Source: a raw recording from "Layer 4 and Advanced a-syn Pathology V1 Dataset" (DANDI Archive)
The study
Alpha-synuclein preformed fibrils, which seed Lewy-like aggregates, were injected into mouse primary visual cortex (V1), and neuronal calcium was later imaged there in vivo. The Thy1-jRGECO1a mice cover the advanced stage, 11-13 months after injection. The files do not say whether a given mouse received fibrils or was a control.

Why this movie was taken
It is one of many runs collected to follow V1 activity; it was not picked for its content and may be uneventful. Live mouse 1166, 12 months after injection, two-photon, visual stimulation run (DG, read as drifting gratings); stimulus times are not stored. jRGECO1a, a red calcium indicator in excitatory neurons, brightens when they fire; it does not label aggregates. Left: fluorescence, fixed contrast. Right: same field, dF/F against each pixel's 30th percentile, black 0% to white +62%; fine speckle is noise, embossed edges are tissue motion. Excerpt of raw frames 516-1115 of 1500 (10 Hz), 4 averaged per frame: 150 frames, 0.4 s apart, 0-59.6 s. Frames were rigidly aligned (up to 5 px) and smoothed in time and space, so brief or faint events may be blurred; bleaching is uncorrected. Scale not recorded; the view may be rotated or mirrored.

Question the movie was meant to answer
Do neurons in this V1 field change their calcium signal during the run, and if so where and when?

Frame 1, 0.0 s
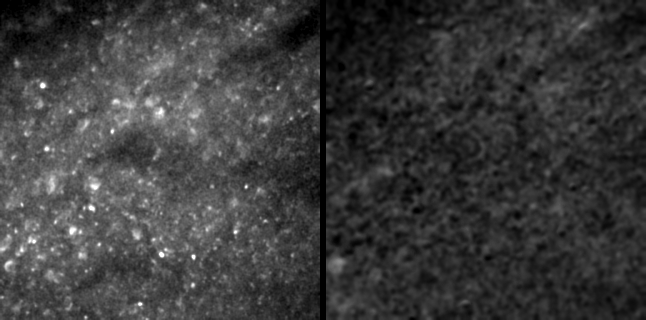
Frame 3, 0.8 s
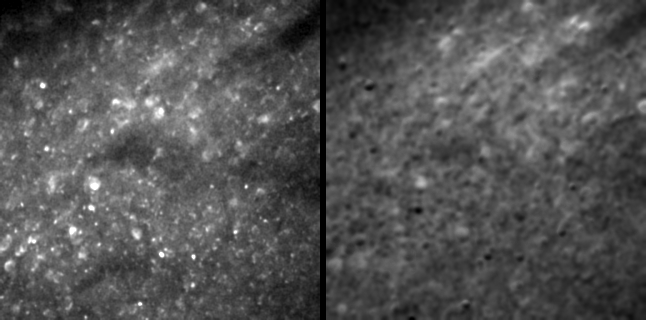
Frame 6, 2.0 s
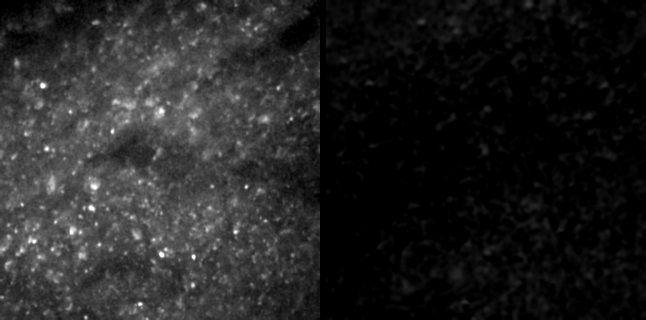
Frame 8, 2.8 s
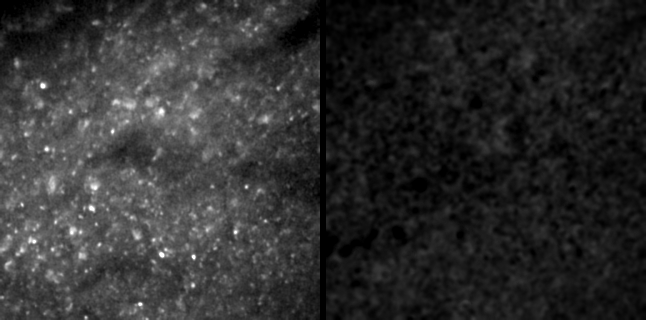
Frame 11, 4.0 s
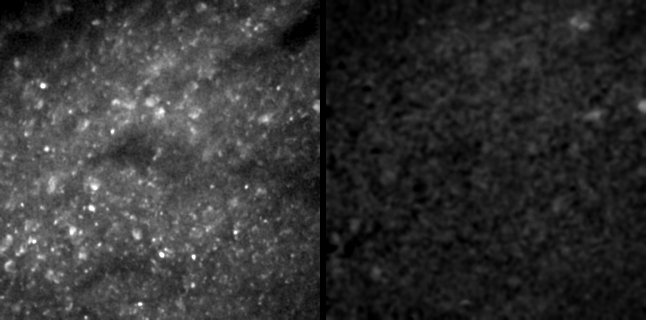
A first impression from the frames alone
One edge soma is repeatedly active while the network is quiet. Seen: signal at what appears to be the same soma stands out at 0.0, 6.8, 10.0, 12.4, 25.2, about 31-32.4 and 57.6 s. Several of these (6.8, 10.0, 32.0, 57.6 s) fall when surrounding neuropil is low or below reference. The earlier notes treated these mostly as separate edge-cell events. Inference: this neuron may be weakly coupled or oppositely phased to the population, tuned to stimuli that drive the rest poorly, or unusually excitable. It may stand out in troughs partly because neuropil contamination is lowest then, and it lies at the border, where alignment is weakest.

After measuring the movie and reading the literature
Edge neuron is loosely coupled, not opposite-phase
One nerve cell at the edge of the picture really does brighten repeatedly, but only 3 of its 13 peaks fall while the surrounding tissue is quiet, no more than chance, and it stands out in the picture then largely because the background is darkest.

Tests that could not be run come first. There are no stimulus times, treatment labels or aggregate labels, the raw frames were not available, and the two other runs of this mouse show other fields. Nothing here tests tuning, pathology or persistence of this cell.

The first reader saw something real. A ring-shaped neuron at the left border brightens repeatedly at the listed times. The signal is one compact soma, and residual shift is at most half a pixel and unrelated to its trace.

The claim that it is active while the network is quiet fails as a rule. Of 13 peaks, 3 fall in the lowest third of field activity, 4 in the middle and 6 in the highest; chance gives 4.3 in the lowest (p 0.83). The reader's list omitted peaks at 16.4, 20.8, 27.6 and 37.6 s. The display favours the quiet ones: the cell's excess over its surround is smaller in troughs (3.7 against 6.6), but relative to that surround it is larger (4.3-fold against 1.5-fold), because the background is cut to black. Two of the four quiet sightings, 6.8 and 57.6 s, are falling flanks of earlier peaks. Two episodes, about 10 s and 31-32.4 s, do stand apart from the field.

Opposite phase is not supported. Zero-lag correlation with the field is 0.40 with 0.7 neuropil subtraction (p 0.007) and 0.29 with one-to-one subtraction (p 0.085). Full regression gives -0.18 (p 0.078), but this also sets the typical ROI near zero. The reader's refutation criterion is met clearly at 0.7 and only marginally at 1.0.

Loose coupling is supported, with limits. The cell has lower coupling than most of the 59 active ROIs (19% lower at coefficient 1, 8-10% at 0.7), but the bootstrap range is wide (7-49%, 2-29%), and 5 of the 11 active ROIs nearby are lower still. Against a wholly ordinary reading, its peaks are no closer to bursts than chance (4 of 13), the median ROI has no trough peaks at all, and only 6 of 59 ROIs, the target included, reach its share.

Cells with much of their top activity in troughs were found in 5 of 5 other movies, in 20-70% of ROIs against 12% here. Weaker field synchrony in those movies may be why, but that was not tested.

The nearest opened paper, PMC6557841, already describes a continuum from soloists to choristers among pyramidal cells in mouse V1 (also). The record does not mention this cell, and no paper for the dataset was found. A real but ordinary observation, nothing new in kind.

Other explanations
1. Opposite-phase neuron: about 5%. For: r -0.18 under full regression. Against: p about 0.08; that coefficient (1.9) also puts the median of 59 ROIs at -0.01 (though the target still ranks in the lowest 3%); r positive at 0-1; 3 of 13 peaks in troughs.
2. Different stimulus tuning, as a cause of the loose coupling: about 30%, can overlap the main explanation. For: field power peaks at 0.25 Hz (43%), the soma's is spread over 0.18 (14%) and 0.25 Hz (12%). Untestable without stimulus times.
3. Unusually excitable cell: about 10%. For: dF/F standard deviation in the top 2% of 59 ROIs. Against: slow decay is not special (autocorrelation at 0.8 s 0.39 v median 0.34; 22 of 59 as high or higher, counting itself); size depends on baseline and focus.
4. Neighbour bleed or border motion: under 5%. Against this dismissal: one neighbour correlates at 0.41.
5. Synuclein effect: cannot be assessed.

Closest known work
Nearest: PMC6557841 (opened, passages): two-photon calcium imaging in mouse V1; pyramidal cells show a continuum from weakly coupled soloists to strongly coupled choristers. Same: loosely coupled cells in V1. Differs: spontaneous activity, no synuclein study. Left as new: only that one such cell was seen in this dataset, which is not a new kind of result.
PMC7224697 (opened, passages): population-coupling distribution in mouse visual cortex calcium data (Allen Observatory).
PMC13171287 (opened, passages): macaque V1/V4, same continuum, citing Okun 2015; coupling can change with condition.
PMC8643497 (opened, passages): striatal PFF seeding, S1 at nine months; pairwise correlation unchanged at rest and raised during whisking; no single-cell soloist result.
PMC5519560 (abstract only): strong, coherent neuropil responses to gratings in V1.
PMC4449271 (requested from memory as Okun 2015; not in the collection).

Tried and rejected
Neighbours as source and edge displacement: rejected. Preference for troughs: 3 of 13, p 0.83, rejected. Tight locking to bursts: 4 of 13 against 32% expected, rejected. Full regression as evidence of opposite phase: rejected as over-subtraction. Unusually slow decay: not found.
Could processing have produced it? The soma and its events, unlikely. The impression of quiet-time activity, yes in part: the right panel clips below the 30th percentile, so troughs go black and the cell stands out. Four-frame averaging and 1-2-1 smoothing widen events and can carry signal from a burst into the next trough; they limit timing to about 0.4-0.8 s. Uncorrected drift was removed by slow detrending. Up to 6 frames are clipped at a pixel in the search box. The 60 s excerpt is 40% of the run, so rank and coupling may not represent the rest. ROIs were threshold-picked, and the field mean includes all cells.

